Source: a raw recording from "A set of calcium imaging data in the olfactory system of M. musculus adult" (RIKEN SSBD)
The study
Two-photon GCaMP imaging follows the adult mouse olfactory system from sensory neurons to olfactory bulb mitral/tufted cells, comparing activity during nasal airflow and during odors at several dilutions.

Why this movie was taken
It is one of many recordings, mostly fast narrow strips meant to follow single sniff cycles. A living, tracheotomized mouse receives artificial sniffing (one cycle per 0.6 s, inferred) and acetophenone 1:100 (inferred from the label) for 12 s. Stimulus times are not recorded; onset near 55 s is inferred from sampled trials of the series, which would put the end near 67 s. GCaMP3 reports calcium in mitral/tufted cells (dendrites in glomeruli, inferred). Both panels show the same 366 x 24 µm strip, 0.66 µm per pixel. Top: fluorescence (gray). Bottom: dF/F against the 48-53 s mean; black no change, red +30%, yellow +80%, white +150% or more, blue -25%, cyan -50%. Frames are 0.101 s apart, each averaging 3 scans, covering 48.0-75.8 s of an 81 s recording. The dF/F is blurred (4 µm), detector offset is not subtracted, and motion and bleaching are uncorrected.

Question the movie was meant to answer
Does calcium in these mitral/tufted structures change with sniff cycles or around the odor period, and if so where, when and in which direction?

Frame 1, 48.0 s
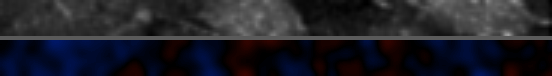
Mitral and tufted cells, the output neurons of the olfactory bulb, report their calcium here through GCaMP3. Each typically sends a primary dendrite into one glomerulus, where it branches into a tuft and receives glutamate from the axons of sensory neurons that share one odorant receptor. Two brighter patches of fine-textured neuropil, roughly 60-70 µm across, are probably such tufts in two glomeruli. The dark gap between them probably holds unlabelled periglomerular cells or a vessel. A dimmer stretch at the other end of the strip, with thin processes and a small bright spot, could be another glomerulus cut near its edge.

In other work, nasal airflow alone can drive some sensory neurons and pace the bulb, while periglomerular and granule cells inhibit the output neurons. Acetophenone could therefore raise calcium in some glomeruli and lower it in others, on top of any sniff rhythm.

For now the cells sit near their resting calcium, about 7 s before the inferred odor onset. Departures from baseline are weak, go both ways and do not fill either glomerulus. The dimmer stretch lies slightly below its mean, which could be a sniff phase, slight movement or noise; one frame cannot separate these.

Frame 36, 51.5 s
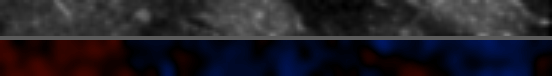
Before the inferred odor onset, the far glomerulus's output neurons already follow a rhythm at the inferred sniff interval. Their tufts swing by roughly 10-15% between trough and peak about every 0.6 s, with peaks at 49.3, 49.9, 50.5 and 51.1 s, the later ones about 10% above baseline. At 51.5 s they sit in a trough, slightly below it. Plain airflow, moving air over mechanically sensitive or odor-exposed sensory neurons, is the likeliest pacemaker; in other work, such input and its bulb targets lock to sniffing without added odor (PMC7378796).

The middle glomerulus instead fluctuates slowly and irregularly: near 5-10% above baseline at 49.0 and 49.6-49.9 s, about 14% below it at 50.8 s, and back near it by 51.3 s. Spontaneous activity or uneven inhibition from periglomerular cells could produce this.

The dimmer stretch rises only about 5-8%, at 48.9 s and again from 51.1 to 51.5 s, evenly across its neuropil and stopping just short of the small bright spot. This shared behavior strengthens the idea that it is a glomerulus of its own. The tissue holds its position and the three regions differ, which argues against a field-wide brightness change.

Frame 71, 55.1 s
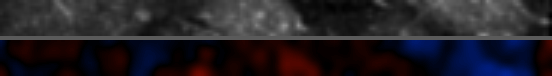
The two bright glomeruli show two kinds of pre-odor activity. The middle glomerulus's output-neuron tufts go through a slow calcium swing of their own: GCaMP3 is about 6% above baseline by 52.0 s, peaks near 13% at 52.6 s, fades by 53.4 s with weaker bumps at 53.7 and 54.1 s, and dips about 11% below at 54.6 s. By 55.1 s it is back near or slightly above baseline, most clearly at its edge beside the dark gap. This is slower and less regular than a sniff, so spontaneous or locally inhibited activity fits better.

The far glomerulus keeps its sniff-interval rhythm, with peaks at 51.7, 52.3, 52.8, 53.5, 54.2 and 54.8 s, mostly 7-10% above baseline, and troughs a few percent below it. At 55.1 s it is simply in a trough. Its regular return to the same levels argues against bleaching or steady focus drift.

The dimmer stretch loses its earlier rise by 52.2 s and shows a similar one, about 7%, at 53.8 s. A faint sniff-interval ripple of about 2% underlies this, trailing the far glomerulus by 0.1-0.2 s. No clear odor response stands out yet at 55.1 s.

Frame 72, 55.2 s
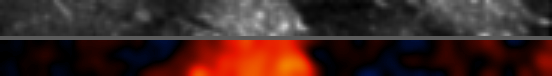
The output-neuron tufts of the middle glomerulus fire up together, the first change here that clearly exceeds the earlier fluctuations. Between 55.1 and 55.2 s GCaMP3 climbs from near baseline to roughly 25-50% above it across the whole tuft, highest beside the dark gap, where the rise stops abruptly. The texture stays in place and the neighbouring regions do not brighten comparably, so movement is an unlikely cause.

The timing fits the inferred odor onset, so acetophenone drawn in by a sniff has probably recruited this glomerulus's sensory axons. Their glutamate would depolarize the tufts and open calcium channels; in other work, glutamate spillover, gap junctions and spikes spreading back into the dendrites help sister cells act together. A strong spontaneous or airflow-driven burst remains possible until later sniffs are seen.

The dimmer stretch stays near baseline. The small spot at the far glomerulus's outer edge begins to rise, to about 15%. The far glomerulus returns from its trough to slightly above baseline, as it has at this point of every recent cycle, so this step alone need not be an odor response.

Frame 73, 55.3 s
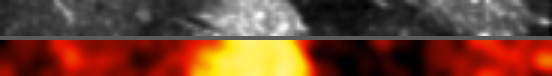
The output neurons of all three glomerular regions are now active, led by the middle one. Its tufts climb from roughly 25-50% to about 100% above baseline within 0.1 s, almost uniformly across the neuropil. Such a steep, shared rise suggests that sensory input is still arriving, with recurrent excitation among sister cells probably adding to it, though GCaMP3 also lags the calcium itself.

The other two regions follow more weakly. The dimmer stretch rises patchily by roughly 10-30%, most (about 30-35%) near its thin process, perhaps a dendrite. The far glomerulus reaches roughly 15-30%, more at its outer edge. Its upstroke comes when its airflow rhythm was due, but it already exceeds every pre-odor peak, so the sniff now carries a stronger stimulus. The small outer spot reaches about 50%. The dark gap stays mostly near baseline, so scattered light or a field-wide brightening explains this poorly.

Acetophenone probably activates receptors with different sensitivities, so more weakly driven glomeruli would respond later and less. Lateral excitation between glomeruli remains possible.

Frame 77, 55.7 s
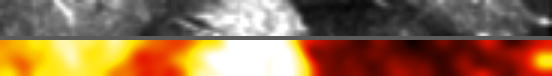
The odor-recruited circuit now splits into three time courses. The middle glomerulus's tufts pass about 150% above baseline by 55.5 s and stay there through 55.7 s, at the display's ceiling, so a sniff ripple on top could be hidden. The dimmer stretch turns out to be strongly driven, not weakly as I suggested: its neuropil averages above 80% at 55.5 s and about 90% at 55.6 s, then begins to ease, with its thin process above 100%, consistent with an active dendrite. A less responsive band still separates the two, favoring separate glomerular inputs over spread from one to the other.

The far glomerulus produces a brief pulse instead of a plateau: its tufts reach about 30% at 55.4-55.5 s and sink to about 15% by 55.7 s. The peak comes 0.6 s after the last pre-odor one and is three to four times as high, so the odor has probably strengthened a sniff-paced input that was already there. A small spot at its outer edge stays near 80%, so it probably belongs to a differently driven cell or neighboring tuft. The dark gap's slight rise is probably scattered or out-of-focus light.

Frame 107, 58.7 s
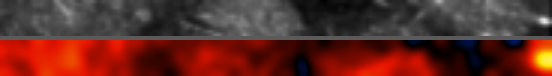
The glomerular circuit is shutting down its strong response although, on the inferred timing, acetophenone is still present, and each sniff marks the decline. The dimmer stretch dips to about 60% above baseline at 55.9 s, recovers to 85% at 56.2 s, falls to about 25% by 57.1 s, then rises again to 40-50% at 57.4, 57.9 and 58.5 s. The middle glomerulus's tufts stay near the display ceiling until 56.7 s, with a slight dip at 56.3 s. They fall to about 128% at 56.9 s, rebound to 135% at 57.1 s, pause near 57.7 and 58.4 s, and reach about 13% by 58.7 s. These rebounds show that input still arrives with each sniff but counts for less. Sensory-neuron adaptation or presynaptic inhibition of their axons fits; in other work, glutamate onto these dendrites often adapts over successive inhalations, more so at higher concentration (PMC8059884).

The far glomerulus instead answers every sniff: peaks of 40% at 56.0 and 56.5 s shrink to about 30% by 58.3 s, with troughs down to near 5%. Its outer spot strengthens to about 95-120%, rippling slightly later. Opposite trends in one strip make focus loss unlikely.

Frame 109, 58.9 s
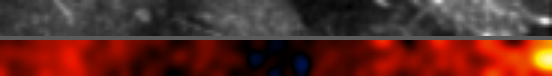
The far glomerulus's output neurons answer yet another sniff while the other two glomeruli keep shutting down. Their tufts rise from a trough near 5% above baseline at 58.7 s to about 17% at 58.8 s and 25% (up to 40% toward the outer side) at 58.9 s, with the bright neuropil strengthening in place. This is the seventh pulse since 55.4 s, each about 0.6 s after the last, so repeated sensory volleys are the likeliest cause.

This glomerulus can therefore still be driven almost as well as at the start. Its airflow rhythm before the odor had the same interval, so the odor seems to amplify each sniff's volley rather than create the rhythm.

The middle glomerulus slips to baseline, with small patches below it, and the dimmer stretch eases from about 30% to 20%. The middle tufts gain no visible calcium from this sniff, although they did from the preceding ones, so adaptation or inhibition has probably gone further there. The outer spot stays above 100%.

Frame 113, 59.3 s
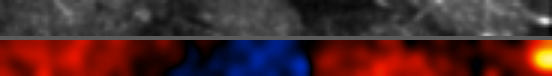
The middle glomerulus's output neurons now pass from recovery into suppression. Their calcium keeps falling past the pre-odor level, and the deficit spreads within 0.4 s from a few patches, deepest beside the dark gap, to nearly the whole tuft, at roughly 5-15% below baseline. A slow GCaMP3 tail would settle at baseline, so these cells have probably lost some of their ordinary airflow-driven or spontaneous activity. Periglomerular or granule-cell inhibition, adapted sensory axons or a hyperpolarization after strong firing could each do this. The steady texture and elevated neighbors argue against field-wide bleaching or focus loss, though this tuft also dipped before the odor.

The far glomerulus's latest pulse fades from about 25-40% to below 10% in most of its neuropil by 59.3 s, the usual trough before its next sniff. The neuropil on its inner flank does the reverse, climbing to about 25% as the tuft empties, so it may belong to other cells.

The dimmer stretch holds near 20-25%, and the outer spot remains above 100%.

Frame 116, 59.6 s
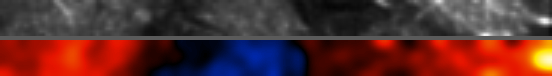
The far glomerulus's output neurons fire up again on schedule, one inferred sniff after their last rise. Between 59.3 and 59.4 s their tufts leave the trough, starting at the outer side, and by 59.5-59.6 s most of the neuropil sits about 20-40% above baseline. Since the odor began the pulse has come about every 0.6 s without a miss, so rhythmic sensory input explains it far better than relief from inhibition alone. The inner-flank neuropil fades from roughly 25% to 10% as the tuft rises, strengthening the idea that it belongs to other cells.

The dimmer stretch eases to about 15%, then climbs broadly to 20-40% at 59.6 s and peaks at 59.7 s, some 0.2 s behind the far glomerulus. It has trailed by about this much since the odor began, so its receptors may respond later in the sniff.

The middle glomerulus stays about 5-15% below baseline through the same cycle, so its sensory drive is probably still weakened or outweighed by inhibition.

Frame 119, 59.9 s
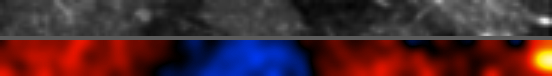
The far glomerulus's output neurons complete another brief calcium pulse, so sensory drive still arrives as a short volley that GCaMP3 largely clears before the next. Their tufts fall steadily from about 20-40% above baseline at 59.6 s to roughly 10% across most of the neuropil by 59.8-59.9 s. The whole pulse lasts one inferred cycle.

The dimmer stretch keeps its later timing: it peaks near 30% at 59.7 s, while the far tuft is already falling, and eases to roughly 20% by 59.9 s. Its smaller swing on a raised level suggests more sustained drive or slower clearance.

The inner-flank neuropil climbs to about 20-30% as the far tuft empties, again out of step with it. It may belong to cells driven at another sniff phase, or released from inhibition.

The middle glomerulus sinks slightly further, to about 15-20% below baseline, with no sign of a sniff-driven rise. The outer spot remains above 100%.

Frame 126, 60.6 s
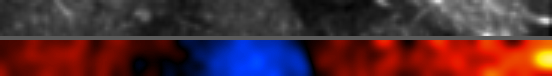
The far glomerulus's output neurons keep a clear rhythm, most simply explained by sensory volleys arriving with each artificial sniff. From about 10% above baseline, their tufts begin rising at 60.0 s, reach about 33% at 60.1 s, fall to roughly 15% by 60.4-60.5 s and rise again at 60.6 s. The interval is the same 0.6 s as before the odor, but the swing is about twice as large, although no airflow record is available to confirm the pacing.

The dimmer stretch repeats its lag, peaking near 25% at 60.3 s and sinking to about 15% as the far tuft restarts. This phase difference argues against a shared movement artifact and fits differences in receptor activation or local inhibition.

The inner-flank neuropil peaks at 60.0 s, weakens by 60.2-60.3 s and recovers by 60.5 s, so it runs about 0.2 s ahead of the far tuft and is highest when the tuft is lowest.

The middle glomerulus deepens to about 20% below baseline without a visible sniff ripple, so its suppression outlasts individual sniffs.

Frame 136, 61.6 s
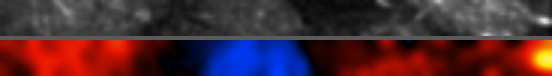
The far glomerulus's output neurons keep pulsing at the inferred sniff interval, so repeated sensory volleys still fit best. Their tufts reach roughly 35-40% above baseline at 60.7 s, fall to about 10% by 61.1 s, are back above 30% at 61.3 s and sink to about 10% by 61.6-61.7 s. This is the eleventh odor-period pulse, only modestly smaller than the largest early ones.

The dimmer stretch again follows about 0.2 s later, with peaks near 25% at 60.9 s and 61.5 s and a dip between. Its mean level and its swing hold steady.

The inner-flank neuropil peaks near 25% at 61.1 s, when the far tuft is emptiest, and again at 61.7 s. The nearby sharp processes dim at those moments because they pulse in step with the far tuft, so they probably belong to it. The tissue's lateral movement in step with the sniff is below 0.1 µm, far too small to produce these opposed swings; small movement in depth cannot be excluded.

The middle glomerulus stays about 20-25% below baseline without a clear ripple, so its suppression persists.

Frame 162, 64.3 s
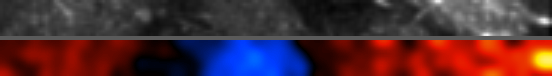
The bulb's output neurons have settled into a maintained odor state: two glomeruli stay active in separate sniff phases while the middle one stays suppressed. The far glomerulus's tufts pulse without a miss, reaching roughly 30% above baseline at 61.9, 62.5, 63.2, 63.8 and 64.4 s and falling to about 5-12% between. The rhythm keeps its 0.6 s interval with little fatigue.

The dimmer stretch peaks 0.1-0.2 s after each of these, at about 30% at 62.1, 62.7, 63.4 and 63.9 s, with troughs near 20% that deepen to about 12% by 64.2-64.3 s. Its sustained component is therefore beginning to decline while its sniff swing persists.

The middle glomerulus holds 20-25% below baseline, slightly deeper at its center. About five seconds of suppression outlasts a brief after-hyperpolarization, favoring sustained inhibition or weakened sensory input. In other work, suppressed calcium in these cells nearly always came with reduced glutamate input (PMC8059884), which favors the latter. A slow drift of under 1 µm since the odor began could alter the depth of the deficit.

The inner-flank neuropil again rises whenever the far tuft empties, about 0.2 s ahead of its next peak.

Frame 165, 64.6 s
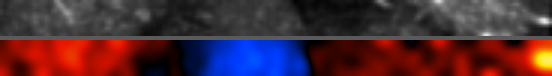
The bulb's output neurons pass activity from one glomerulus to another within a single inferred sniff, a clear example of their phase offset. The far glomerulus's tufts hold about 30% above baseline at 64.3-64.4 s, then fall to roughly 10-18% across most of the neuropil by 64.6 s. Over the same 0.3 s the dimmer stretch climbs from about 14% to 20-30%. Opposite changes with the texture in place argue against a field-wide brightness change.

The far tuft peaks about seven inferred cycles after its 60.1 s peak, so its timing is well kept. Receptors with different sensitivities or odor-arrival times could set the lag, as could local inhibition delaying the dimmer stretch.

The inner-flank neuropil weakens before the far tuft does, to a low at 64.5 s, and is already rising again at 64.6 s, so its usual lead of about 0.2 s is kept. The middle glomerulus stays 20-25% below baseline with no clear sniff ripple, and the outer spot remains near or above 100%.

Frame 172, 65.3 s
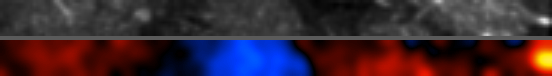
The far glomerulus's output neurons complete a full calcium cycle, the waveform of a sniff-paced volley. Their tufts bottom out near 5% above baseline at 64.7 s, climb to about 30% by 64.9-65.0 s, strongest toward the outer side, then drain back to near 5% by 65.3 s. The troughs lie 0.6 s apart, matching the inferred cycle. GCaMP3's slow kinetics probably smooth a shorter burst of input.

The dimmer stretch keeps time but weakens: it drops from about 24% to 14%, makes a small rise to 18% at 65.1 s, clearest along its thin process, and sinks to about 10% at 65.3 s. Its late volley is therefore smaller rather than skipped, on a level that is itself declining, perhaps because its sensory axons adapt.

The inner-flank neuropil brightens near both troughs, as it has through the preceding cycles. The sharp processes nearby dim then because they follow the far tuft. Lateral movement in step with the sniff is too small to explain either, though slight movement in depth could still affect amplitudes.

The middle glomerulus stays 20-25% below baseline, still without a clear ripple.

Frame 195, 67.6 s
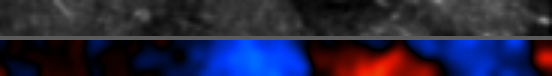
The odor-driven state is collapsing in the two active glomeruli, close to the inferred odor offset near 67 s. The far glomerulus's output neurons still answer volleys, with tufts near 30% above baseline at 65.5, 66.1 and 66.7 s and about 5% between. The pulse due near 67.3 s then fails to appear: they fall to about baseline at 67.2 s and roughly 10-20% below it at 67.6 s, deeper than any trough during the odor. The outer spot falls from above 100% to about 25-35%. The dimmer stretch, whose last small peaks are near 15%, sinks to about baseline.

This shared fall suggests that acetophenone no longer drives the sensory axons. Inhibition outlasting excitation, or sensory neurons too adapted to answer plain airflow, could push the far tuft below rest; loss of the pulse itself favors weak sensory drive.

The middle glomerulus stays about 25% below baseline, so its suppression has not lifted with the others' drive. The inner-flank neuropil rises to 25-30% and stops pulsing while sharp processes beside it dim, so these cells outlast the others briefly, or a focus shift contributes.

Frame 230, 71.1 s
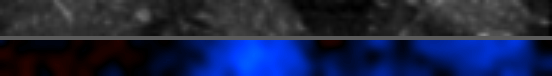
The output-neuron tufts of both bright glomeruli are now held below their pre-odor calcium, so the odor leaves an after-suppression. The far glomerulus deepens from about 15% below baseline at 67.6 s to 20-25% at 68.2-69.4 s and almost loses its sniff pulse. Small pulses then return at 69.1, 69.7, 70.3 and 70.8 s, 0.6 s apart, growing to about 8% as the mean eases to roughly 15% low. Airflow therefore begins to drive these cells again, more weakly than before the odor. Adapted sensory axons could explain both the low level and the missing pulse; lingering inhibition is the alternative. In other work, glomerular responses stayed reduced after a 30 s odor because the sensory neurons had adapted (PMC4585128). The middle glomerulus stays about 25% low.

The other responders run down. The outer spot reaches baseline by about 68.3 s, while the inner-flank neuropil falls from 25-30% to about 5% by 68.8 s and to baseline or just below by 69.4 s. Movement alone explains this fade poorly; some of their signal was probably calcium.

The dimmer stretch hovers at baseline, arguing against uniform bleaching, though local focus drift remains possible.

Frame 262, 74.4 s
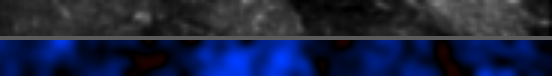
The far glomerulus's output neurons are coming out of their after-suppression, while the middle glomerulus largely stays in it. The far tufts pulse with each inferred sniff again, peaking 6-9% below baseline at 71.4, 72.0, 72.6, 73.2 and 73.9 s and falling to 13-18% below between, and reach only about 3% below at 74.5 s. Both the rhythm and the gradually rising mean suggest that airflow drive is returning to this glomerulus, though inhibition may also be fading. The middle tufts remain about 25% low until 73.9 s and ease to nearer 18% by 74.4 s.

The dimmer stretch is about 3% above baseline at 71.6 s, then slips roughly 5-10% below it by 74.4 s, with no strong new volley.

From about 73.0 s the tissue shifts by about half a micrometer and probably changes focal depth: bright points at the far glomerulus's edge fade, the small spot changes shape, the thin process fades and new fine structure sharpens in the middle tuft. The middle tuft's easing and the narrow rise on the far glomerulus's inner flank are therefore weak evidence for calcium. The far pulses predate the shift and keep their interval across it, so they are not its product.

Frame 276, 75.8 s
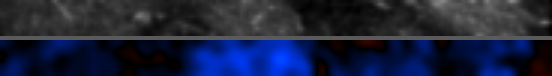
The far glomerulus's output neurons have regained much of their airflow rhythm by the end of the view. Their tufts peak near baseline at 75.0 s, fall to about 12% below it at 75.4 s and rise again by 75.7 s. The swing of roughly 10% is close to that before the odor, around a mean still somewhat low. These cells therefore answer plain sniffs again, as adapted sensory axons would when they recover, although fading inhibition remains possible.

The middle glomerulus's output neurons stay suppressed, about 20 s after their burst and some 9 s after the inferred odor offset. Their tufts remain about 15-25% below baseline, slightly less than the 25% or so of earlier seconds. The easing is largest where new fine structure has sharpened, so the focus change may account for it, but a small start of recovery is also possible. Lasting inhibition or adapted sensory axons could hold them down.

The dimmer stretch comes up only to about baseline at 75.1-75.3 s and slips a few percent below by 75.6 s, some 0.2-0.3 s after the far peak. This resembles the earlier order but is too small to stand alone.

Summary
Sensory axons sharing one odorant receptor converge on a glomerulus and excite mitral/tufted tufts, while local interneurons restrain them (known from other work). GCaMP3 shows three probable glomeruli near rest at 48 s. The far tuft already pulses about every 0.6 s with airflow, by 10-15% from trough to peak, while the middle one drifts slowly and irregularly. From 55.2 s, near inferred odor onset, the middle tuft rises together, passing 150% above baseline by 55.5 s. The dimmer stretch reaches about 90%, and the far tuft's pulses grow at once to 30-40%.

The strong responses decline from about 56.5 s in sniff-sized steps, although odor is probably still present. The middle tuft crosses below baseline at 58.9-59.3 s and settles about 20-25% low. The far tuft answers every sniff until 66.7 s, and the dimmer stretch follows 0.1-0.2 s later with a weakening swing. Near inferred offset, by 67.6 s, this activity collapses. The far tuft falls 20-25% low and nearly stops pulsing until 69 s; its rhythm and level then recover together, while the middle remains suppressed at 75.8 s. Weakened sensory drive, probably by adaptation, is the likeliest cause, with inhibition possible; neither was measured.

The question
Yes, for both. Sniff-interval calcium is strong in the far glomerulus before (48-55 s), during and after the odor: its size roughly doubles with odor, nearly vanishes at 67.5-69 s and regrows. Passive movement should not follow that course, and lateral movement in step with the sniff is below 0.1 µm. The dimmer stretch has a faint ripple before odor and a clear one during it. The middle one shows ripple on its falling burst but almost none (about 1%) while suppressed.

Odor-period changes are localized and go in both directions: activation at 55.2-55.7 s, middle-glomerulus suppression from 59.3 s, and loss of activity in the other two by 67.6 s. Three other trials of the same field repeat this pattern.

Without recorded airflow or odor times, neither cause is proven. Display saturation hides the middle tuft's peak, and depth movement, focus and uncorrected offset limit amplitudes, especially after 73 s.

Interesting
1. The middle tuft's strongest burst gives way to suppression lasting over 16 s, and the far tuft loses both level and sniff pulse after inferred offset. Adapted sensory axons would explain both; in other work, suppressed calcium in these cells nearly always came with reduced glutamate input (PMC8059884). I am confident of the drops, which recur in other trials, less of the cause. Imaging axon terminals and tufts together, with GABA receptors blocked and focus tracked, would separate adaptation from inhibition.

2. The dimmer stretch peaks 0.1-0.2 s after the far tuft in nearly every sniff of the odor period, as at 64.3-64.6 s, while the far tuft's inner flank leads it by about 0.2 s. Receptor sensitivity or local inhibition could set this sniff-phase order. The order recurs in other trials, so my confidence is high; recorded airflow and varied concentration would test its cause.

3. The outer spot stays near 90-120% through most of the odor period, with its own small sniff ripple just after the adjacent tuft's, then reaches baseline by about 68.3 s without going clearly below it. It may belong to a differently driven cell or neighboring glomerulus. Its distinct time course is fairly certain, its identity is not; volume imaging or single-cell tracing would settle it.

